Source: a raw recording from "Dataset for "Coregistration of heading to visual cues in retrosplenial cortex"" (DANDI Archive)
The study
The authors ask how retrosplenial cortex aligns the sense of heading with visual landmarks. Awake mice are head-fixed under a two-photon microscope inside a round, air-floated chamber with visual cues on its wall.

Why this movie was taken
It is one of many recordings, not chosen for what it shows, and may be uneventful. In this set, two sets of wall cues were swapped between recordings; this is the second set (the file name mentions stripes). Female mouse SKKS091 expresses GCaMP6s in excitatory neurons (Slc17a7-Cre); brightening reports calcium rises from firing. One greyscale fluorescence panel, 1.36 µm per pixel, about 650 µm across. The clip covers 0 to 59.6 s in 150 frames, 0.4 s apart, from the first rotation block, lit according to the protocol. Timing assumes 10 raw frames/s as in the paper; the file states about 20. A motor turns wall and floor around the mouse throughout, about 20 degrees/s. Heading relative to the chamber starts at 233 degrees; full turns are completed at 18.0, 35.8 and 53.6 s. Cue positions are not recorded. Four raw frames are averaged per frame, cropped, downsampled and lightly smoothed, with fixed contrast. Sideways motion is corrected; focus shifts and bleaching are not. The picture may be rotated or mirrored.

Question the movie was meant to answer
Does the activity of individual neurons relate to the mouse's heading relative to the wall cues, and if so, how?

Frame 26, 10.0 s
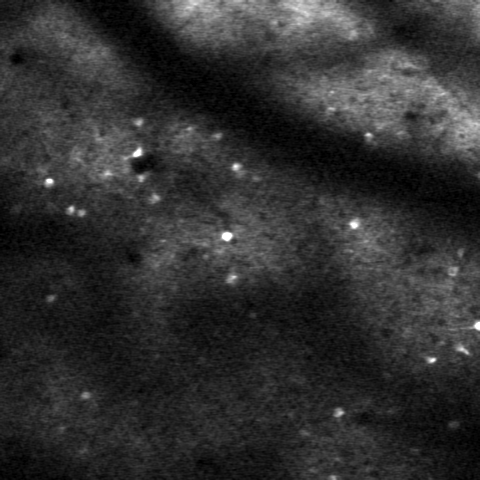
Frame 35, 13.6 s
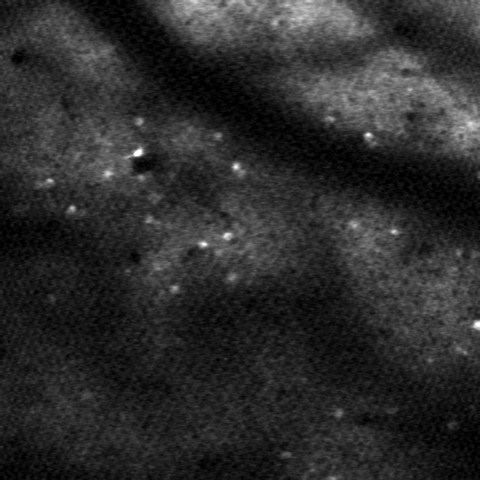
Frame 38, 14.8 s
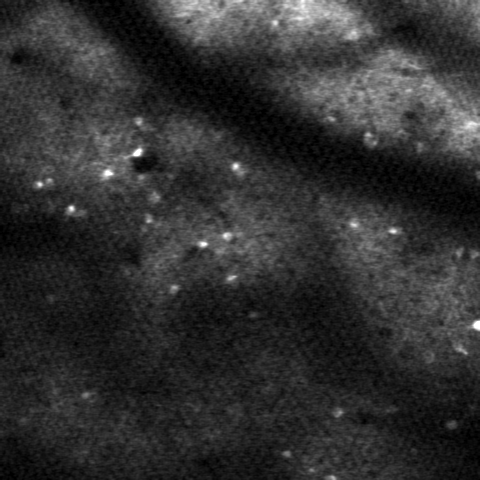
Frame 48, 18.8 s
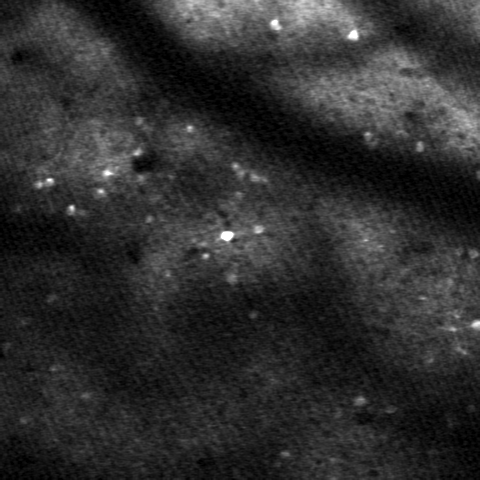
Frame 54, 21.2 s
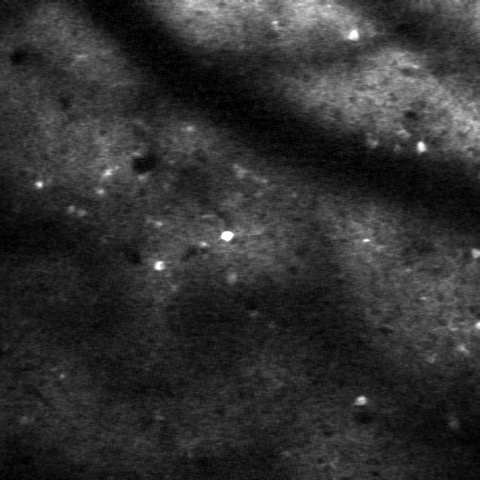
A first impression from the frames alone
One neuron keeps its onset heading for three turns, and the clip stops just at the fourth test. Seen: onsets at 6.0, 24.0 and 41.6 s, that is 6.0, 6.0 and 5.8 s into each turn, within about 10 degrees, while the adjacent cell keeps another time course. The amplitude falls by about half after turn one although onset heading does not move. This is the only clear candidate for heading or cue tuning. Three passes chosen from about 177 spots, plus weaker activity at 12-17 s, leave chance open. The fixed timing predicts a fourth onset at about 59.4-59.6 s, exactly where the clip ends, so the following raw frames give an unbiased test.

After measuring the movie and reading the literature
A retrosplenial cell fires at one repeated heading
As the chamber turned around a head-fixed mouse, one brain cell lit up at nearly the same heading on three of three full turns, as expected from the heading cells this study already describes, but the clip ends before a fourth turn can test it.

The mouse's head is fixed while wall and floor revolve about every 18 s. One neuron near the right edge brightens as heading passes about 350 degrees on three of three full turns. Half-rise falls at 349, 357 and 2 degrees, so the first reader's timing is right. The spot is compact and soma-like, the picture moves by at most 0.2 px, and the neighbour follows another course, r -0.32. Averaging four raw frames blurs onset by about 8 degrees but cannot create the rhythm.

The decisive tests are missing or unhelpful. The fourth pass is cut off at its onset: the last frame rises from 6 to 20 units, but one of 53 quiet-period jumps was as large, and the partial fourth turn does not match significantly, p 0.15. Darkness, another speed and a turning first-cue chamber are not in the supplied clips.

Is it more than luck? Among 218 spots this cell's profile is the most repeatable, 0.78. The chance that the best of all spots does as well is 0.027, and removing shared activity changes nothing. Against that, single pairs of turns are marginal (p 0.04-0.08). Eleven of 218 spots pass at p<0.01 here, against 2 of 138 in the same field with the chamber still. Two of four other rotation movies show a similar excess and two do not. A heading- or cue-tuned cell is the best reading, at about 65%; shared arousal remains, since the population also swells near 6, 24 and 42 s.

Some details need correcting. Amplitude falls to half on turn two and partly recovers, and the peak slides from 1 to 25 degrees while onset stays. The fall is not special: 132 of 218 spots are stronger on turn one than two. Nor is the cell the only candidate. Two dimmer cells, (311,349) and (379,411), peak within 30 degrees on all four passes, and five of the eleven repeatable spots match on the partial fourth turn. That success did not carry over: 2 of 44 in the other rotation movies.

The source paper describes this phenomenon: its Fig. 1G caption presents a neuron responding at the same heading across turns, and 14.2% of cells qualify. Stable preference with falling response size is known in retrosplenial vision (PMC7438634). Which signal drives this cell is untested, because cue positions are unrecorded and rotation is nearly constant. The finding is real but ordinary. Reading the cell through the recording's later turns would settle its tuning.

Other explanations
1. Brain-state or arousal waves shared by many cells, about 14%. For: population mean also peaks near 6, 24 and 42 s; r 0.58 with the cell. Against: score unchanged after removing the population mean; whole-field shift null gives p 0.028 for the best spot. The population mean score itself is not significant (p 0.25).
2. Chance among 218 spots, about 12%. For: selection, three turns, no significant fourth-turn match. Against: corrected p 0.027.
3. Another event tied to the turning chamber (motor or floor seam, odour, sound, stepping), about 7%. Not excluded, since wall and floor turn together and no behaviour is supplied.
4. Optical or processing artefact, about 2%. Neighbour bleed-through is opposed by r -0.32; in-plane shift is 0.2 px or less. Focus shifts are uncorrected, but a focus change would hardly brighten one soma and not its neighbour. Four-frame averaging limits onset precision to 0.4 s, about 8 degrees; rigid registration, cropping and smoothing cannot make an 18 s soma-sized rhythm. The interference pattern covers the whole picture and the ring subtraction reduces it.
The amplitude fall is shared across the field, so adaptation, state, or the high early activity are more likely than a property of this cell. Bleaching is unlikely for this cell: turn 3 exceeds turn 2.

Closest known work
Nearest: PMC10082791 (opened): same dataset and phenomenon, over many turns and cells. Left as new: nothing beyond one example cell over three turns.
PMC7438634, Powell et al. 2020 (opened in passages): retrosplenial visual preferences largely stable over weeks, while response size declines within a session more than in V1 (0.35 vs 0.11). Same: kept preference with falling size. Differs: screen gratings, many trials, no rotating chamber.
PMC7064342 (opened in passages): retrosplenial cells anchored by visual landmarks on a virtual linear track, not heading.
PMC6124005, PMC9761682 (search openings only): directional cells in moving rats.

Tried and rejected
Neighbour bleed-through (r -0.32). In-plane motion and repeated frames. Population mean as sole cause. Fourth-turn test of this cell: not significant. First-cue movie: the chamber is still throughout that clip, so tuning cannot be compared. rec_16005680: same mouse, different field. Held-out fourth-turn match as a general result: 5 of 11 here but 2 of 44 in the other rotation movies, so not generalised. An amplitude fall specific to this cell: rejected, since it is field-wide. Literature search for a turn-by-turn fall in a rotating chamber: none found in two searches.

